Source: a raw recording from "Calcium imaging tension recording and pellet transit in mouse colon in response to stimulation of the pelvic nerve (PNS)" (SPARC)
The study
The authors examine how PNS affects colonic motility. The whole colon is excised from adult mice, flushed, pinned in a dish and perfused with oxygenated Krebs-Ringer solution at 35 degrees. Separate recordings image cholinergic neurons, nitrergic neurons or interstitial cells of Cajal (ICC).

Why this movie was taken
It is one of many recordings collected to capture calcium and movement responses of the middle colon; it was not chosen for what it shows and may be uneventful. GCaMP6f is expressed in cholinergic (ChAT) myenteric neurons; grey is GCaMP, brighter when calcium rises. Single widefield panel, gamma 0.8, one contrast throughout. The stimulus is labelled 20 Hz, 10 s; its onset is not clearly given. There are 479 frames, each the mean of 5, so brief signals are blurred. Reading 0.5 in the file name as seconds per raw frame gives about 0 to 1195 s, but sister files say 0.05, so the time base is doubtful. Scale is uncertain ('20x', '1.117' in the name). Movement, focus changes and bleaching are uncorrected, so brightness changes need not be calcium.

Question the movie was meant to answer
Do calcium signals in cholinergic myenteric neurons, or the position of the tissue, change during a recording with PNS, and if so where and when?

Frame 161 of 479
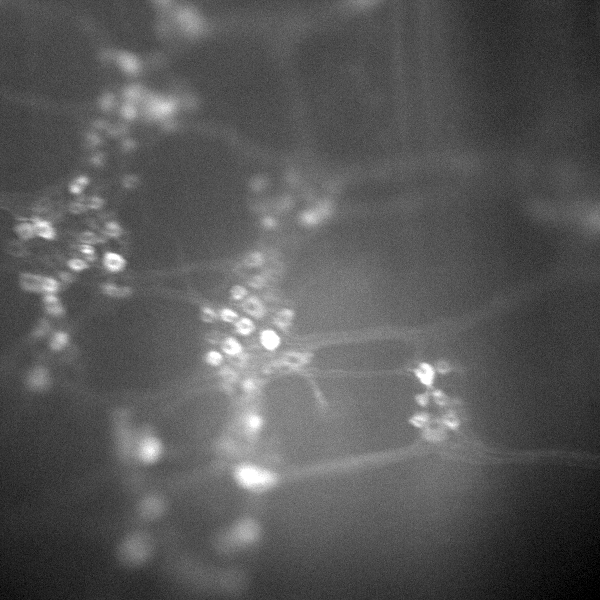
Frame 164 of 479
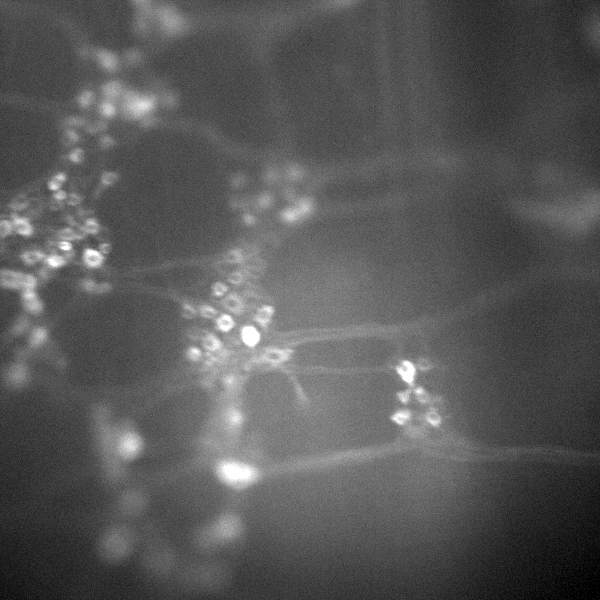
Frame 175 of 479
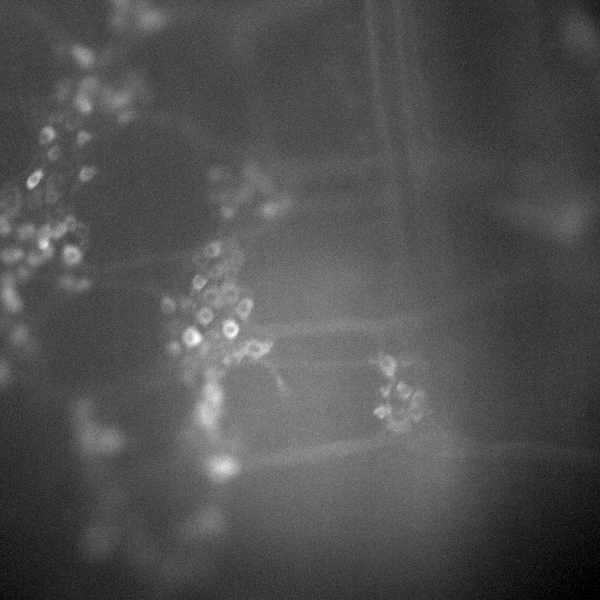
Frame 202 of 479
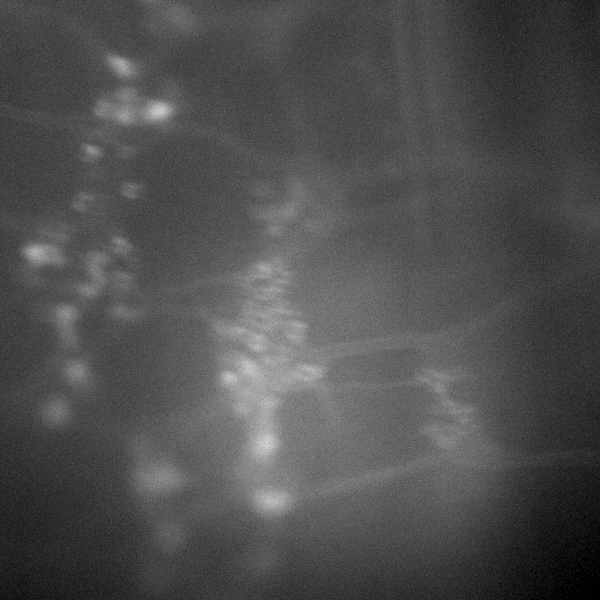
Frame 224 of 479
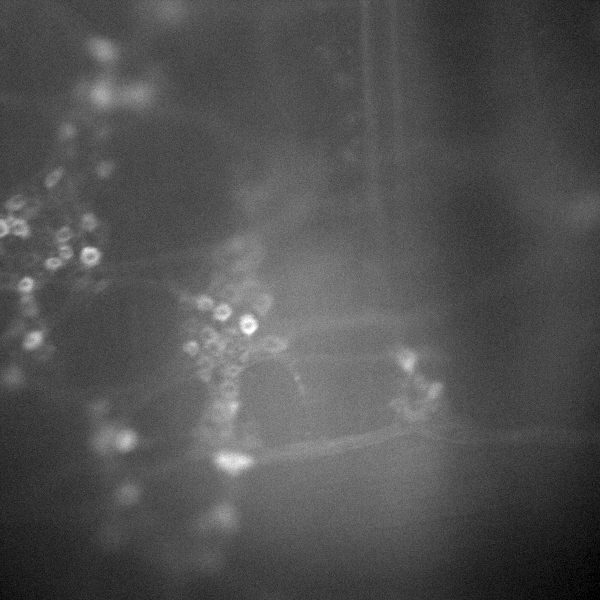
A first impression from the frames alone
A quiet gap is followed by shared rebound volleys about 1.8 s apart. Most somata are dim at frame 192, yet by 219 separated cells in all three ganglia are intense. The notes find repeated steps about seven frames apart, strongest in the third volley. Silence and then grouped volleys with movement reversal resemble rebound after a drive ends, or a patterned spontaneous event. Coordinated firing near 2 Hz is known in mouse colon. Averaging five frames leaves about 4 frames per second, so rhythms that fast would be largely hidden, and the 1.8 s spacing may be an envelope of faster firing.

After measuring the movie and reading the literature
Gut nerve cells pulse together after nerve stimulation
About 10 seconds after a pelvic nerve stimulus to a mouse colon should have ended, a minority of the nerve cells in view (11 of 30 automatically chosen spots) brightened again in about five grouped pulses, probably as the late part of the evoked gut contraction rather than a special rebound.

After pelvic nerve stimulation, some cholinergic neurons in this mouse colon brighten a second time in grouped pulses. The claim I keep is narrow: 11 of 30 automatically chosen ROIs (7 of 18 dense, 2 of 7 right, 2 of 5 loose) rise again, 17 of 30 join no volley, and 4 of 30 join all five. Tests of cause (train length, nicotinic block, tension, unaveraged data) cannot be run here, so the mechanism is untested.

Timing first. The response starts at frame 123-124 and falls after about 163. A very probable parent paper, PMC11937701, used 20 frames per second and a 10 s train from 30 s, so one shown frame is very likely 0.25 s. The volleys then fall about 10.5-18.5 s after the train. That this file followed the protocol is inferred.

The grouping is real within this recording. Steps gather near frames 203, 211, 217, 225 and 233; shuffled timing never matched it, and shifting ganglia against one another weakens it (p=0.007). At frame 218, active cells jump while equally blurred non-responding neighbours do not, so focus cannot explain that volley.

Several measurements go against the first reading. The gap is not quiet: it holds 53 step onsets against 44 later, themselves grouped, though those ROIs favour cells active then. All three ganglia step together at only three of five volleys, with one or two right-ganglion ROIs each, and no single pair is robust. Regular spacing is not established (p=0.53). The first step is inflated where fast tissue motion stops. Similar single-cell intervals occur before and after.

The best explanation, about 60%, is the late phase of the evoked neurogenic contraction. Published PNS contractions last about 40 s, and a rightward movement precedes the first volley, as that paper describes before local contraction. Two ChAT+CAGGS movies also have a larger second whole-field phase, but late peaks there are 5.5-6 frames apart and clearly rhythmic in only one; one nNOS movie shows no clear response. A true rebound, a spontaneous event and movement-driven firing remain open.

Averaging five frames weakens a 1.9 Hz rhythm without turning it into 0.53 Hz, but firing near 3.5 Hz could alias to that, and each step may hide a burst.

Coordinated myenteric bursting at about 1-2 Hz is known, as are 1.9 Hz oscillations in cholinergic neurons of this preparation. What is left is a slower, partial grouping in one trial of one animal: a modest new case of a known kind.

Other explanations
1. True post-stimulus rebound, about 12%. For: strongest grouped steps follow a brief dim period. Against: starts about 10 s after the nominal end; stepping continues through most of the gap (53 onsets); no inhibition measured.
2. Separate spontaneous or patterned event, about 12%. For: single cells burst at similar intervals before and after (median 8 and 9 frames against 7); 2 of 3 baseline right onsets fall near dense ones. Against: later right onsets show no alignment (28% against 29% chance, n=39).
3. Drive from tissue movement or stretch, about 10%. For: a fast rightward move and reversal bracket the first volley. Against: speed uncorrelated with pooled steps (0.02); later volleys come during slow movement. Tension not measured.
4. Movement or focus artefact for the whole event, about 4%. For: contributes to the 203 step. Against: blur-matched neighbours at 218.
5. ICC or phasic rhythm, about 2%: 12/min (5 s) in PMC11937701, too slow for 1.9 s.

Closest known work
Nearest: PMC11937701 (opened, passages). Same: preparation, stimulus, cell class; cholinergic responses through a long PNS contraction, with oscillations. Differs: 1.9 Hz; no gap-then-volley or cross-ganglion analysis found.

PMC8355373 (opened, passages). Same: large populations of myenteric neurons in coordinated repetitive bursts, about 1-2 Hz. Differs: faster; distension or propulsion; recorded from muscle.

PMC7418536 (opened, passages). Same: bursts in which individual neurons take part only partially. Differs: viscerofugal neurons at 2 Hz in motor complexes, not PNS.

PMC4639702 (opened, passages). Same: synchronized prolonged bursts after anal stimulation; activity about 10 s after contraction onset in a spontaneous CMMC. Differs: no PNS or volley timing found.

Koh 2022 PNAS (reference title only, not opened): post-stimulus responses from ICC. A lead only.

Left as possibly new: slow grouped steps (about 1.9 s) in a minority of cholinergic cells over up to three ganglia after PNS, in one recording.

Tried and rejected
- Duplicated frames: none (minimum frame difference 5.8 grey levels).
- First loose-ganglion track failed (correlation near 0); replaced.
- Selection bias: automatic ROIs chosen outside the volley window cut responders from 16/25 to 11/30 and showed the gap is not silent.
- Motion speed as cause: r=0.02. Focus: blur-matched neighbours.
- Strict periodicity: not supported. Fixed lag across all ganglia: not found.
- Averaging: at 4 frames/s a 1.9 Hz rhythm is attenuated but does not fold to 0.53 Hz; about 3.5 Hz could. Step timing is limited to one frame, 0.25 s.
- Projection: single widefield plane view, so overlying out-of-focus light is mixed in; contrast and gamma were fixed throughout.
- Literature searches found no report of this exact pattern.

